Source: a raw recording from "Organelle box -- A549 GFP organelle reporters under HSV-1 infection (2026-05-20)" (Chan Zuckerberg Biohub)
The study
Live A549 human lung adenocarcinoma cells, each well carrying one of eight GFP-tagged organelle markers, are left uninfected or given mCherry-tagged herpes simplex virus 1 (HSV-1) at MOI 3 and filmed on a spinning-disk confocal every 3 h.

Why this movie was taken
It is one of 14 infected EEA1 fields in one well; 9 uninfected fields come from well D4. Nobody chose it for what it shows. Four panels show one field. Top left: GFP-tagged EEA1 (early endosomes), a maximum projection that may not span the cells' whole depth. Top right: label-free phase reconstructed from brightfield, one plane. Bottom left: the virus's mCherry, which fills infected cells, one plane. Bottom right: Hoechst (DNA), one plane. There are 8 frames, at 0 to 21 h after virus addition; 0.349 µm per pixel. Contrast is fixed, with gamma 0.7, and the brightest parts can saturate. Bleaching, drift and focus are uncorrected. Cells can move, divide or detach unseen between frames, and fields of one well may overlap, so they are not independent replicates.

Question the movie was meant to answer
The record states none. A neutral one: do the EEA1 signal, cell shape, viral mCherry and DNA stain change over 21 h after virus addition, and if so when and in which cells?

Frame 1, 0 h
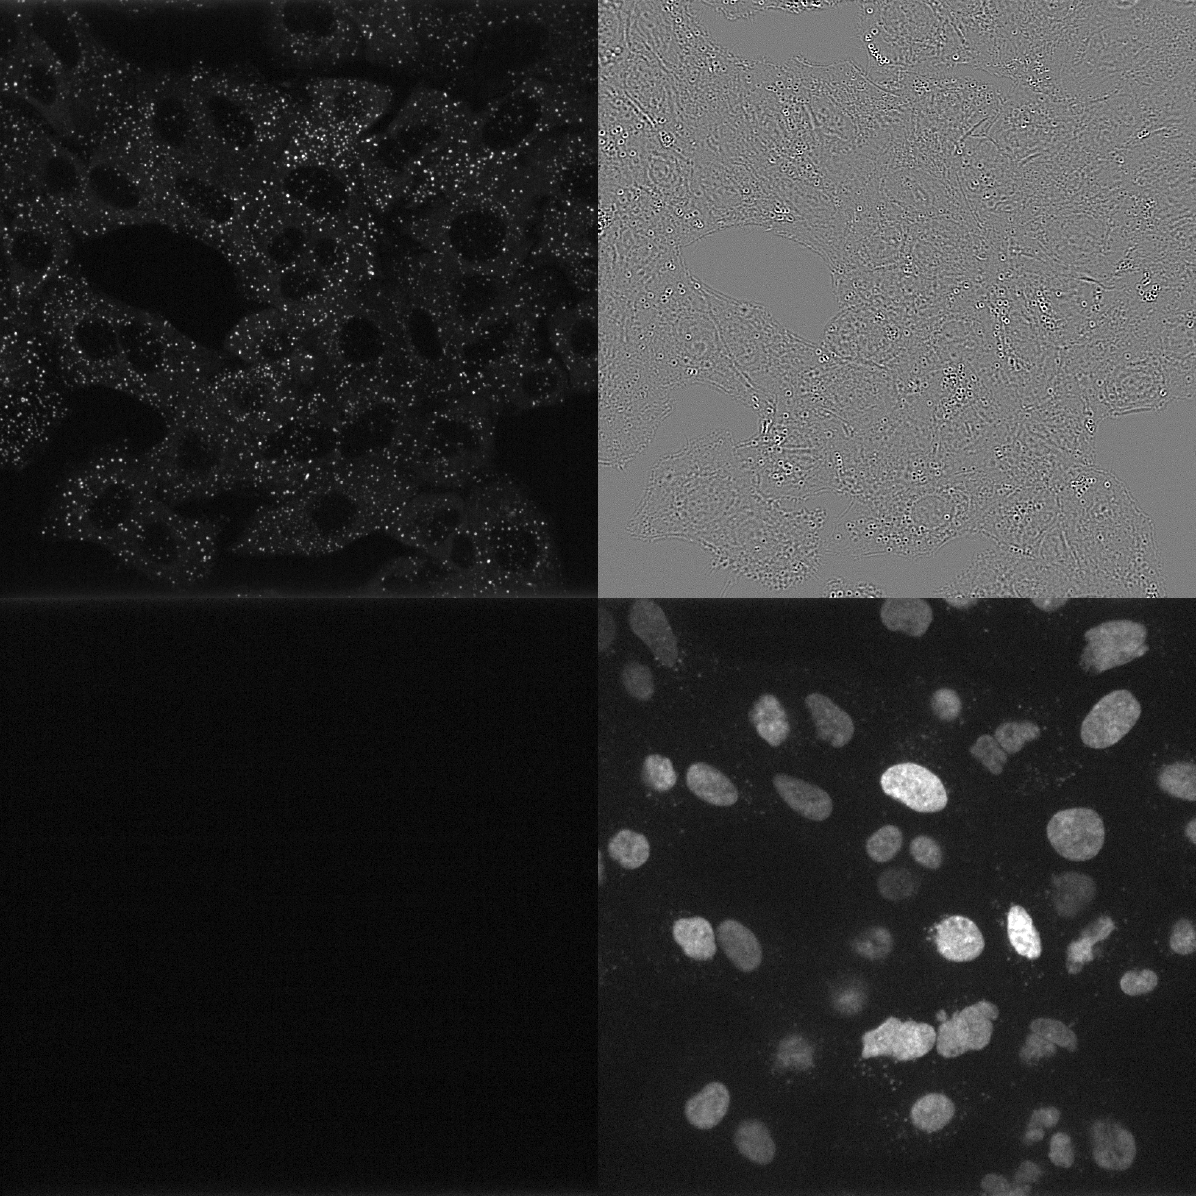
These A549 cells form a flat, nearly joined epithelial sheet whose early endosomes are probably still sorting cargo as in an uninfected culture. EEA1 is a tether: it binds Rab5 and the lipid PI3P on early endosomes and draws incoming vesicles together to fuse, and the cargo is then recycled or sent on toward lysosomes. Here EEA1 marks tens of separate small puncta per cell, dispersed through the cytoplasm and more crowded beside a few nuclei, over a weak haze that is probably the cytosolic pool not bound to membrane. Nuclei exclude most of that haze.

The cells are well spread, covering over four fifths of the field, with thin margins bordering open gaps and refractile granules, perhaps lipid droplets or other vesicles, clustered in many of them. Their DNA is mostly in smooth oval nuclei with textured chromatin; some nuclei are lobed or paired, and staining varies widely, so irregular nuclei predate any visible infection.

HSV-1 is known to enter by fusion at the surface or after endocytosis, then send its genome into the nucleus. No cell shows viral mCherry yet, as expected before viral genes have been expressed; this cannot tell which cells have taken up virus. The experiment can now ask whether endosomes, shape and nuclei change as mCherry appears, and whether they do so in the same cells.

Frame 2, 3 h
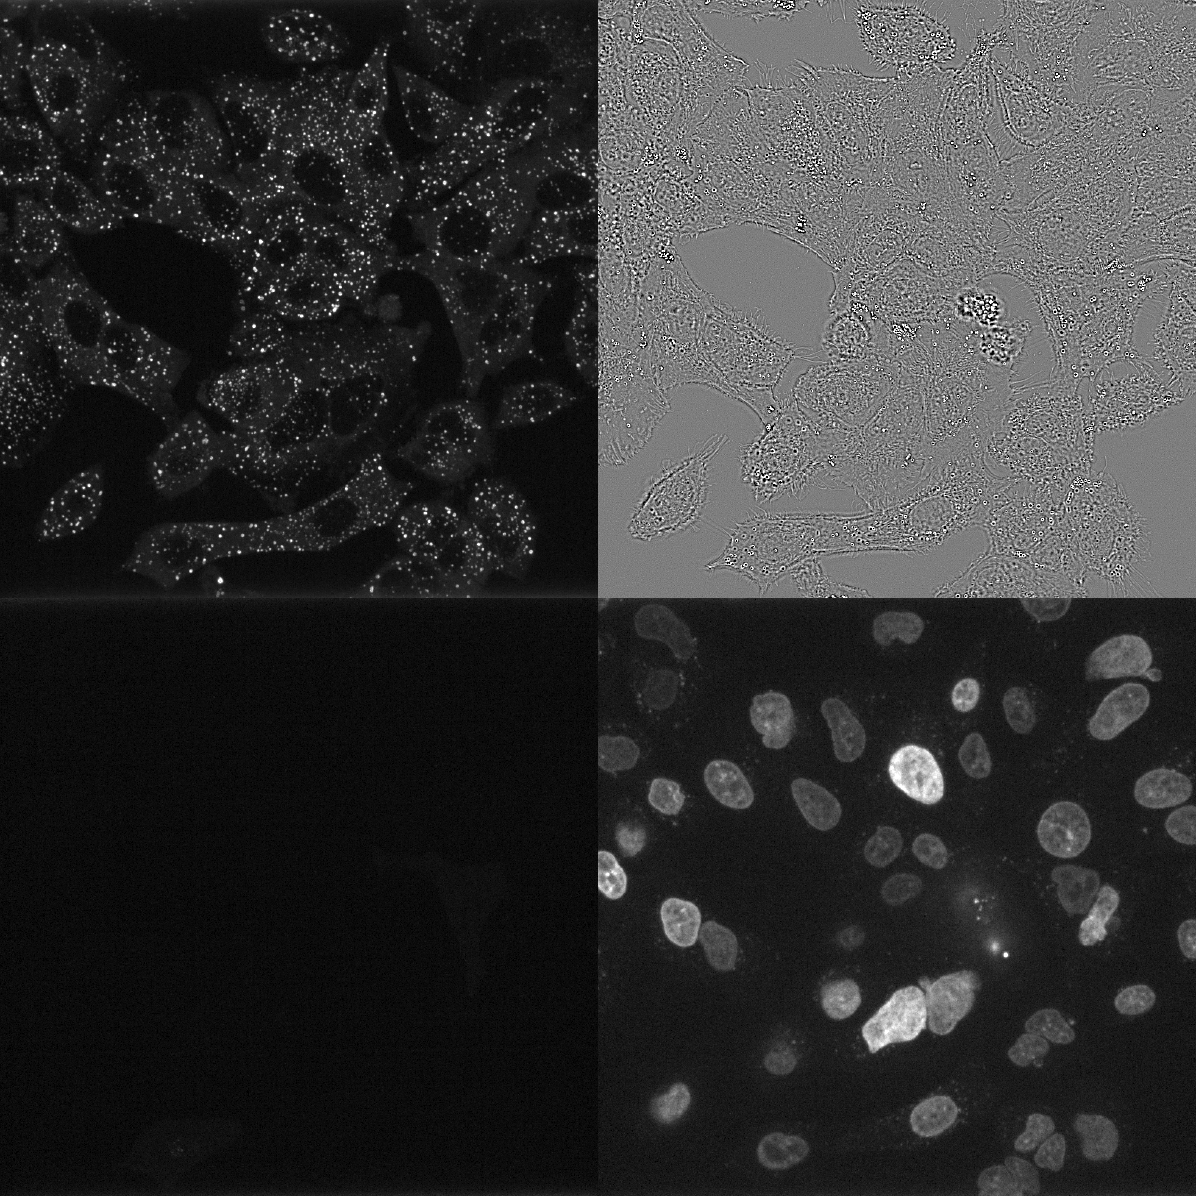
The first cells have begun viral gene expression: mCherry is just detectable in an angular cell beside the open gap and in the left end cell of an elongated pair at the lower margin, where a few faint spots already stand out. Both remain attached with EEA1 puncta. Cells still dark may be infected but earlier in expression.

Many cells, mostly without visible mCherry, have begun to pull in their margins. One formerly broad cell is now a compact spindle with retraction fibres, and gaps have widened. Uninfected fields keep their spread over the same three hours, so a response to the virus or its inoculum is more likely than handling alone, through loss of adhesion or rising contractility. EEA1 puncta are brighter and often look larger, while their number per cell area has not risen. Phase and DNA detail sharpened at the same time, so better focus may explain much of this; more EEA1 per endosome or endosome fusion cannot be concluded.

Where two brightly stained nuclei lay, two shrunken, granular bodies hold only small condensed DNA fragments and little EEA1. Those cells probably died by apoptosis, without detectable mCherry, so infection is not established as the cause.

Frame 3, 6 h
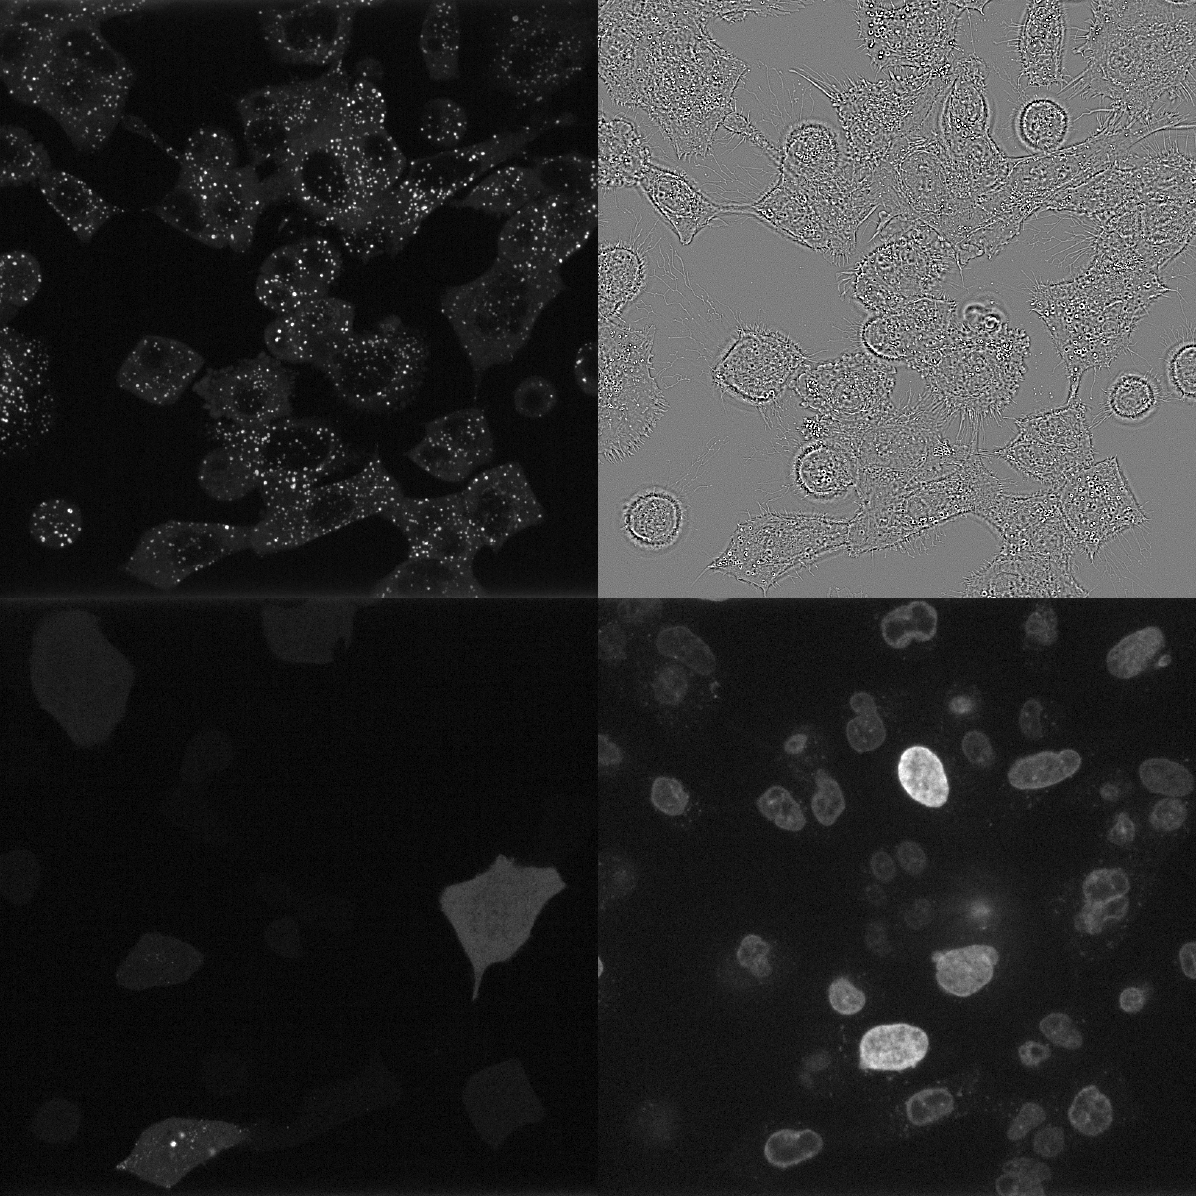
Viral gene expression has spread to many more cells, and the epithelial sheet is coming apart. The angular cell that lit first now has the strongest mCherry. The elongated lower cell also carries bright mCherry spots, perhaps clustered viral protein or cargo in vesicles, while several other cells are weakly positive.

In the angular cell, the lower cell and a positive cell at the upper margin, DNA now outlines the nuclear rim around dark interiors. HSV-1 replication compartments are known to push host chromatin outward, so that probably explains this. Much brighter nuclei in mCherry-dark cells stay filled.

Cells have retracted onto fibres, and several have rounded up, including the earlier spindle, now weakly mCherry-positive. Other round cells remain dark while the strongest expresser is still spread, so rounding does not track mCherry level. Mitosis is not excluded where rounded cells' DNA is out of focus.

EEA1 puncta persist in most cells, including round ones, but are sparse and dim in the strongest expresser, which already had relatively weak puncta at 3 h.

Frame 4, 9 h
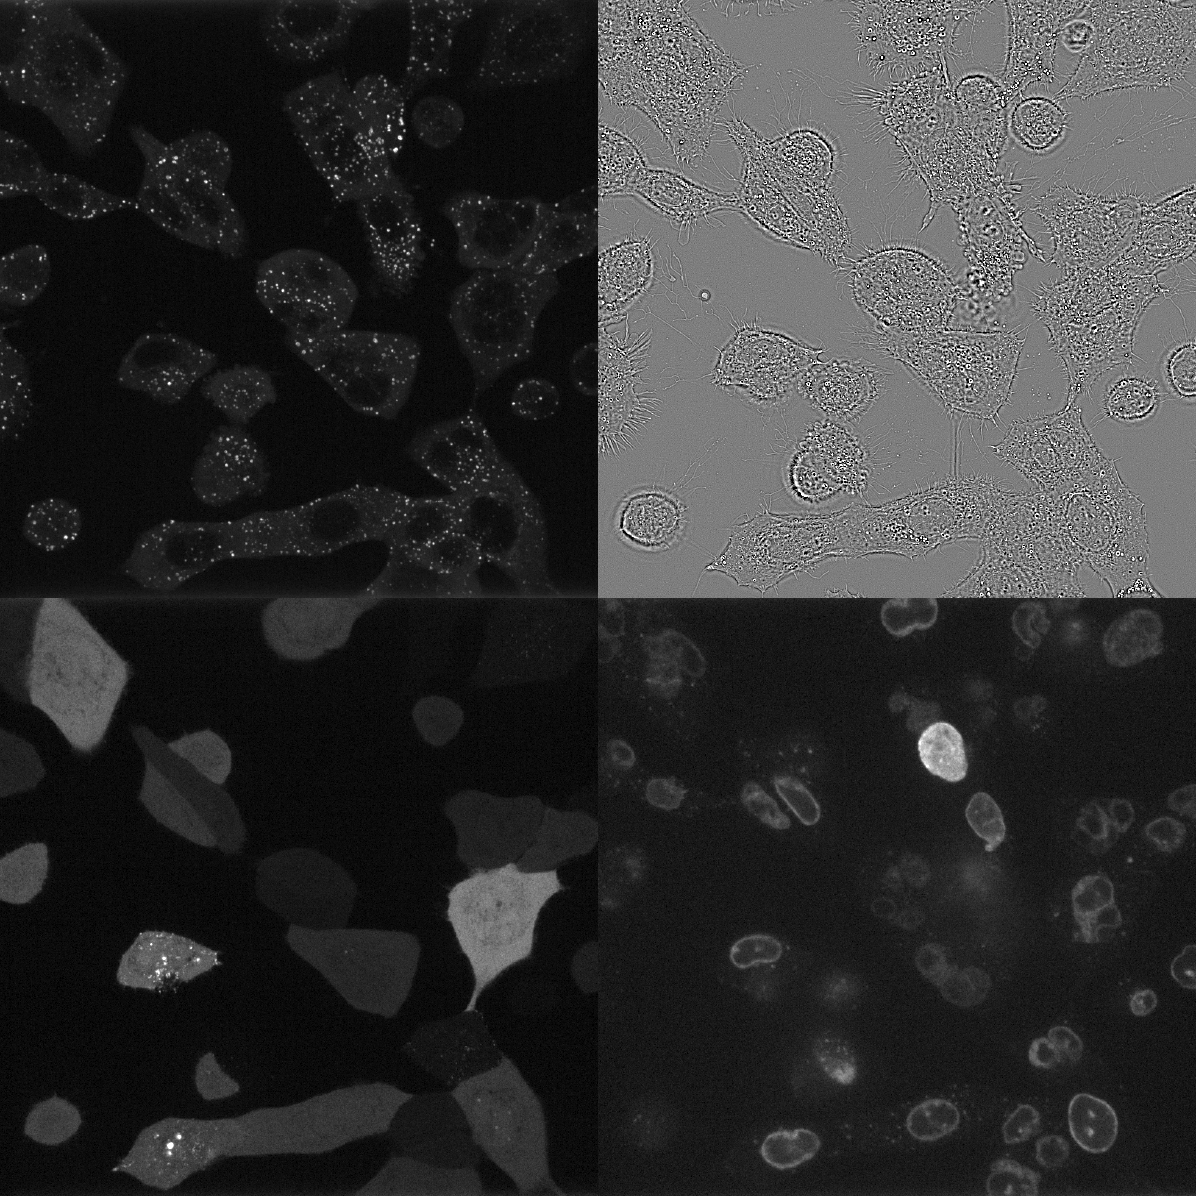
Viral gene expression now reaches most cells, covering about two thirds of the cell area, probably as slower first infections catch up; spread from neighbours is possible but cannot be separated here. mCherry has strengthened in the angular cell and the upper-margin cells, and the faint spots in a second cell, beside the left-hand gap, have become bright.

That cell's nucleus, without a clear rim at 6 h, now has a sharp DNA rim and a dark interior. Similar rims in more mCherry-positive cells strengthen the link between chromatin displacement and infection; uninfected nuclei stay filled over the same hours.

EEA1 puncta are dimmer in the strongest expressers but remain bright in the mCherry-dark upper central cluster. Uninfected fields show no comparable fading, so bleaching alone is unlikely, and some weakly positive cells keep clear puncta.

Only one of the three very bright, filled nuclei is still in focus, in a dark cell. One broad, mCherry-dark cell has gone from its place, now covered by a positive neighbour with two dim nuclei; it probably detached or was displaced. The other has contracted against a rounded positive cell; its DNA looks clumped and speckled, but it is attached and keeps bright EEA1 puncta, so out-of-focus or rearranged chromatin is as likely as death.

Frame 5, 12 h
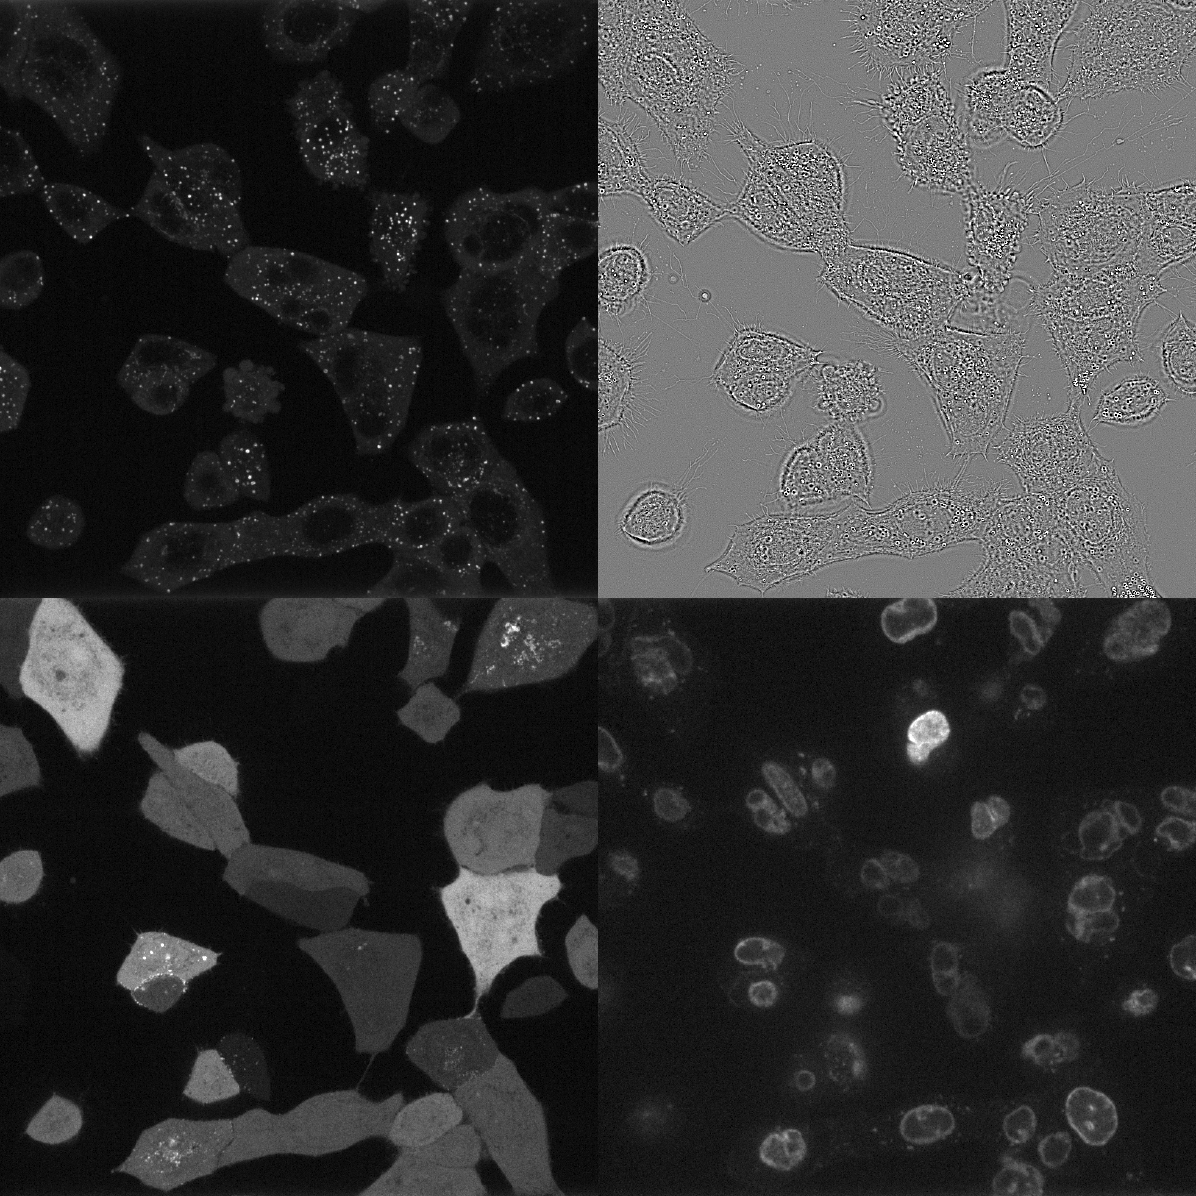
Viral gene expression is still climbing in most cells, and mCherry is increasingly concentrated at particular sites. The upper-right cell, nearly dark at 9 h, now fills with mCherry and bright clusters. Near the left-hand gap, a small, weaker cell pressed against the spotted one is outlined by mCherry spots. Similar spots dot a weak cell beside a rounded positive neighbour, which was dark at 9 h. Virus collecting at contacts could explain both, as could engulfed debris or protein aggregates.

Two rounded cells have partly re-spread while their mCherry rose, so rounding is not necessarily terminal.

The compact cell between these pairs is covered in blebs. Its EEA1 puncta are dimmer but still present over a brighter haze, and its DNA is a blurred, out-of-focus clump. Blebbing comes from cortical contraction and is seen in living HSV-1-infected cells as well as in apoptosis [PMC7948757], so these signs do not settle its fate; its mCherry is undetectable in the imaged plane.

EEA1 is very sparse in the angular cell, whereas the mCherry-dark upper-central cells keep bright puncta, roughly twice as bright as in strong expressers. Yet those cells have contracted and their nuclei are now lobed, so lack of viral signal does not mean they are healthy.

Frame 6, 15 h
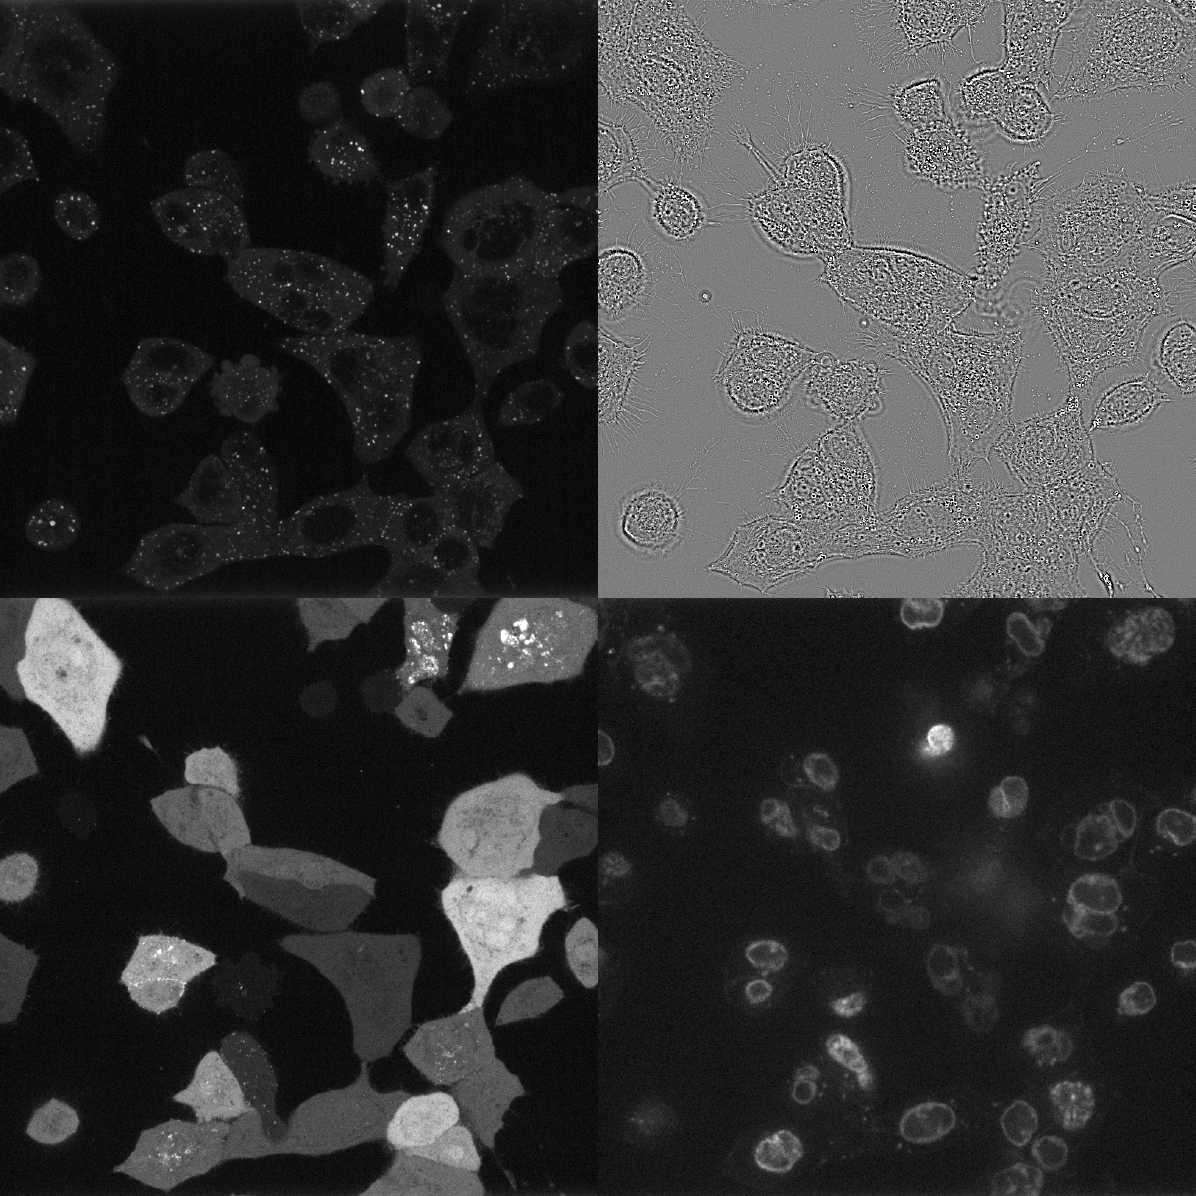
Viral gene expression is still rising, and several cells that lagged are now starting. The small cell beside the spotted one has almost caught up, reaching about four fifths of its mCherry level, while spots now line their shared border. This fits virus or viral protein gathering at the contact but does not show transfer. In the two upper-right cells, mCherry clusters have multiplied into coarse bodies without a matching EEA1 pattern, so they are probably not mainly EEA1-positive endosomes; late compartments or aggregates remain possible.

The blebbing cell is still attached and blebbing, now with faint mCherry, a few spots and visible EEA1 puncta, so it is at least still expressing viral protein. Two small round upper cells and a newly rounded cell at the left are also faintly positive, so at least some contracted cells are late expressers.

The lower-right cell has withdrawn onto long retraction fibres. Its large, rimmed nucleus appears to have become smaller and speckled, suggesting chromatin reorganisation or early damage. EEA1 remains sparse in strong expressers; the adjacent upper-central mCherry-dark cells keep bright puncta.

